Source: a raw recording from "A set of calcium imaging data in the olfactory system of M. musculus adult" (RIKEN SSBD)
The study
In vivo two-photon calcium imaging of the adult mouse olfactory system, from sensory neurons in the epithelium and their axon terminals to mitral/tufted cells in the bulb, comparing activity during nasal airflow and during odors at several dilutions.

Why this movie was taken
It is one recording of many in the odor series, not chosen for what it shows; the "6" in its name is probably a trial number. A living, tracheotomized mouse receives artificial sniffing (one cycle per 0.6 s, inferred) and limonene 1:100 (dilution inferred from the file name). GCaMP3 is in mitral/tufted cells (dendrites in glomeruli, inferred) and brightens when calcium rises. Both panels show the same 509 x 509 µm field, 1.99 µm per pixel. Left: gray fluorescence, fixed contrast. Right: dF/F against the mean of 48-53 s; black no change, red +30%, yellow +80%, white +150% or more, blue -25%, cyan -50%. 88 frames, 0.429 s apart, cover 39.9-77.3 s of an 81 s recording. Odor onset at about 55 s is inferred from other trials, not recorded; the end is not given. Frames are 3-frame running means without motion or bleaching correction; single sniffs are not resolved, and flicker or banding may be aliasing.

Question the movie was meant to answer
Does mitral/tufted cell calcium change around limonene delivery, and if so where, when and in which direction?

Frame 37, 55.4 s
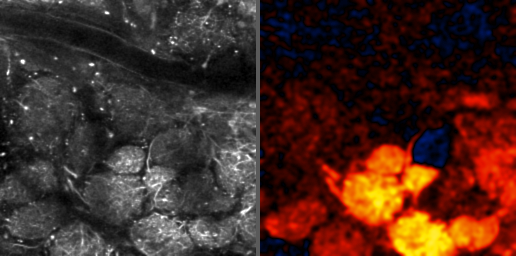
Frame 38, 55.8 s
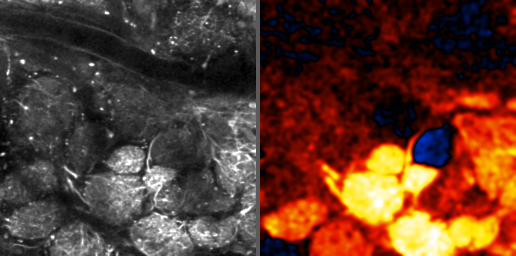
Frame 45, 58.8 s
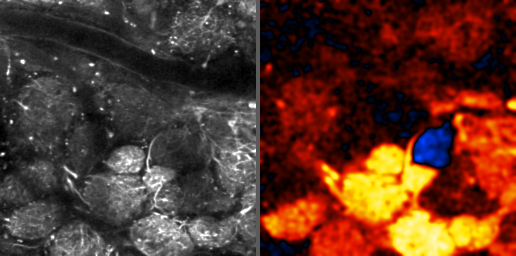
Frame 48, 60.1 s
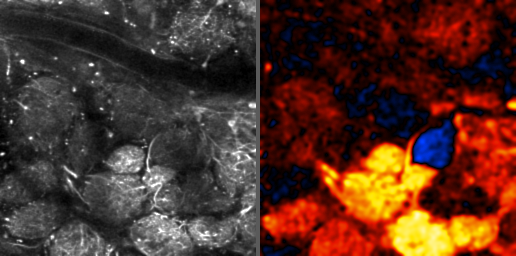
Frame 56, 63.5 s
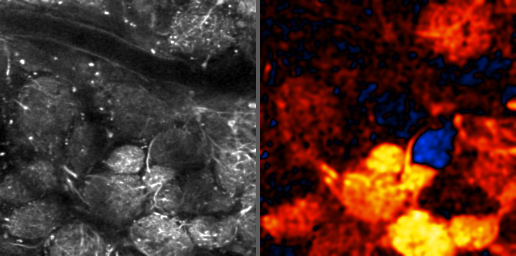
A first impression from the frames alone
One glomerulus is suppressed throughout the odor amid strong excitation, and it already fluctuated on its own under airflow. Seen: from 55.4 s mitral/tufted calcium falls below reference across this glomerulus and stops at its borders. It settles near -15%, stays low while neighbours decay from about 140%, and returns to reference at 68.3 s with the shared collapse. Less noted: the same glomerulus was one of few that changed alone before odor, low at 49.4 s and high near 51.5 s. Inference: its tufts carry a larger airflow-locked drive, which makes suppression visible. Limonene may inhibit them through interneurons or reduce the airflow or receptor-neuron input itself. The loss barely scales with the fading of its neighbours, so it is not simple distance-dependent inhibition from them.

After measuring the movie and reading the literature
Odor quiets the glomerulus most driven by sniffing
In one mouse, three limonene presentations out of three dimmed the same small patch of smell-processing circuitry while most neighbours lit up; of 15 patches measured this one followed the artificial sniff rhythm most strongly, and that rhythm roughly halved during the odor and returned afterwards.

Not tested, and decisive for cause: input to this glomerulus, inhibition block, varied airflow, another odor, another animal. What follows is one glomerulus in three trials of one mouse.

A glomerulus is where one receptor type's axons meet mitral and tufted cell dendrites. Most responsive glomeruli here brighten to limonene. One of 15 regions, about 79 um across, does the opposite: calcium falls by about a quarter on the gray panel's scale (about 15% on the display scale), stays down, and returns when the others collapse. The dimming fills the glomerulus and stops at its borders. It recurs in 3 of 3 trials. Whole-field movement is at most 0.35 pixel and fine structure returns after odor, against refocusing.

The reader guessed that this glomerulus follows airflow. The movie is too slow to show sniffs, but they survive as an alias: a 0.66 Hz line, where a 0.600 s cycle folds at this frame rate. Because rows are scanned at different times, the true frequency can be tested: across seven glomeruli, phases agree at 1.666 Hz and not at 0.66 or 2.99 Hz. This glomerulus has the largest modulation of 15 regions. Seven others share it at 1.8-2.9%, so it did not change 'alone'.

During limonene its sniff modulation falls to about half in 3 of 3 trials, while it rises in excited neighbours; afterwards it returns slightly larger. Frame averaging passes only a fifth of this rhythm, so I checked that a frequency shift does not explain the fall: corrected values fall too. A changed waveform within a sniff remains possible.

The simplest reading is reduced sniff-driven excitation. Published dual imaging leans that way, but its authors also allow interglomerular inhibition in a few glomeruli. I give reduced drive even odds as the main cause.

Two of the reader's inferences need limits. Flat suppression while neighbours fade speaks against proportional inhibition, but saturated inhibition looks identical. And sniff drive does not cause suppression: outside this glomerulus, 33 of 38 strongly locked tiles are excited and none suppressed. It may instead give room to fall: after odor all 38 dip below baseline, against 9 of 59 weakly locked tiles. That is exploratory, tiles are not independent, and the suppressed glomerulus itself does not dip then.

Suppressed glomeruli, and the dependence of visible suppression on baseline activity, are in print. The probable source paper could not be read. What I did not find is the link within one glomerulus: suppression with fall and return of its sniff-locked component.

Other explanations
1. Interglomerular inhibition of the tufts without less input. FOR: beside strongly excited glomeruli; onset and offset shared within about a sample; sparse selective lateral inhibition is published (PMC6367436); PMC8059884 allows it. AGAINST, weakly: depth is flat while neighbours halve, and two nearby regions (upper-centre about 0%, lower-right weakly positive) are not suppressed. Saturated inhibition would also be flat, and inhibition could itself shrink the rhythm, so nothing here excludes it. 0.4.
2. Focal shift or motion. FOR: fine texture correlation falls from 0.97-0.98 to 0.79-0.85 during odor. AGAINST: whole-field shift at most 0.35 px; texture returns to 0.92-0.95; edges match one glomerulus; 3 of 3 trials. 0.02.
3. Blood absorption or detector undershoot. AGAINST: glomerular outline, fast recovery, other dim regions on rows with bright glomeruli not negative. 0.02.
4. The fall of the rhythm is made by averaging or aliasing. The 3-frame mean passes only 0.18-0.21 of this line, so a rhythm or rate change could mimic it. AGAINST: the line is at 0.648-0.660 Hz here in odor against 0.660-0.664 Hz before, where the filter passes slightly more; filter-corrected values still fall (17.3 to 8.3, 18.5 to 8.7, 18.6 to 6.9%) and neighbours rise at the same frequency. A change of waveform within a sniff cannot be excluded. 0.07.
5. Remaining rhythm is light from neighbours. FOR: neighbours oscillate up to 8%. AGAINST: edge and core nearly equal (1.92 against 1.68-1.82); adjacent upper-centre stays 0.6-0.7%. If partly true, the real fall is larger.
6. Pre-odor excursions are spontaneous. AGAINST: regular line and scan-row phase. Below 0.05.

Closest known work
Nearest: PMC8059884 (opened): glutamate and calcium imaging of mitral/tufted tufts; sparse suppressed glomeruli, often with glutamate below baseline; sniff coupling varies by glomerulus and odor. Same: suppression read as reduced excitatory drive. Left as new: in the passages read, no fall and return of a sniff-locked component within a suppressed glomerulus.
PMC11908152 (opened): suppressed mitral/tufted glomeruli among excited ones in awake mice, 14% of categorized glomeruli purely decreasing. Same phenotype; airflow drive not treated in passages read.
PMC6597857 (opened): artificial inhalation; detecting suppression depended on baseline activity. Anticipates 'ongoing drive makes suppression visible'; cells, slow inhalation.
PMC13116878 (opened): glomerulus-specific basal activity partly driven by airflow permits graded decreases to odors. States the idea generally; different sensor, awake mice.
PMC6367436 (opened): sparse strong lateral inhibition; rival mechanism.
PMC7335155 (opened): receptor-neuron antagonism, inhibitory responses noted; a peripheral origin is possible.
PMC3610170 (opened): mitral/tufted glomerular imaging and sniffing, background.
PMC8578712 (not opened).

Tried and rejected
Linear decoding of dF/F from the right panel: rejected, colour scale and detector offset. Plain standard deviation before odor: did not separate this glomerulus (3.0-4.0 against 1-6 elsewhere); split-neighbour covariance (96th percentile of field) and the 0.66 Hz fit did. Negative controls for the line: top-right glomerulus 0.0-0.1%, vessel about null. Odor response against sniff amplitude: none over 15 regions (rho 0.18), positive over 142 tiles (rho 0.44), i.e. sniff-locked places tend to be excited, against 'sniff drive causes suppression'. 0.66 and 2.99 Hz as true rhythm: rejected over seven glomeruli; within this glomerulus alone the test points the same way but is weak. Correlation of suppression depth with neighbours during odor was weakly positive (0.39, 0.18, 0.43), opposite to simple proportional inhibition, and probably contaminated by the shared sniff line. Filter-corrected amplitudes are used only as a check, since correction near the filter null is uncertain.

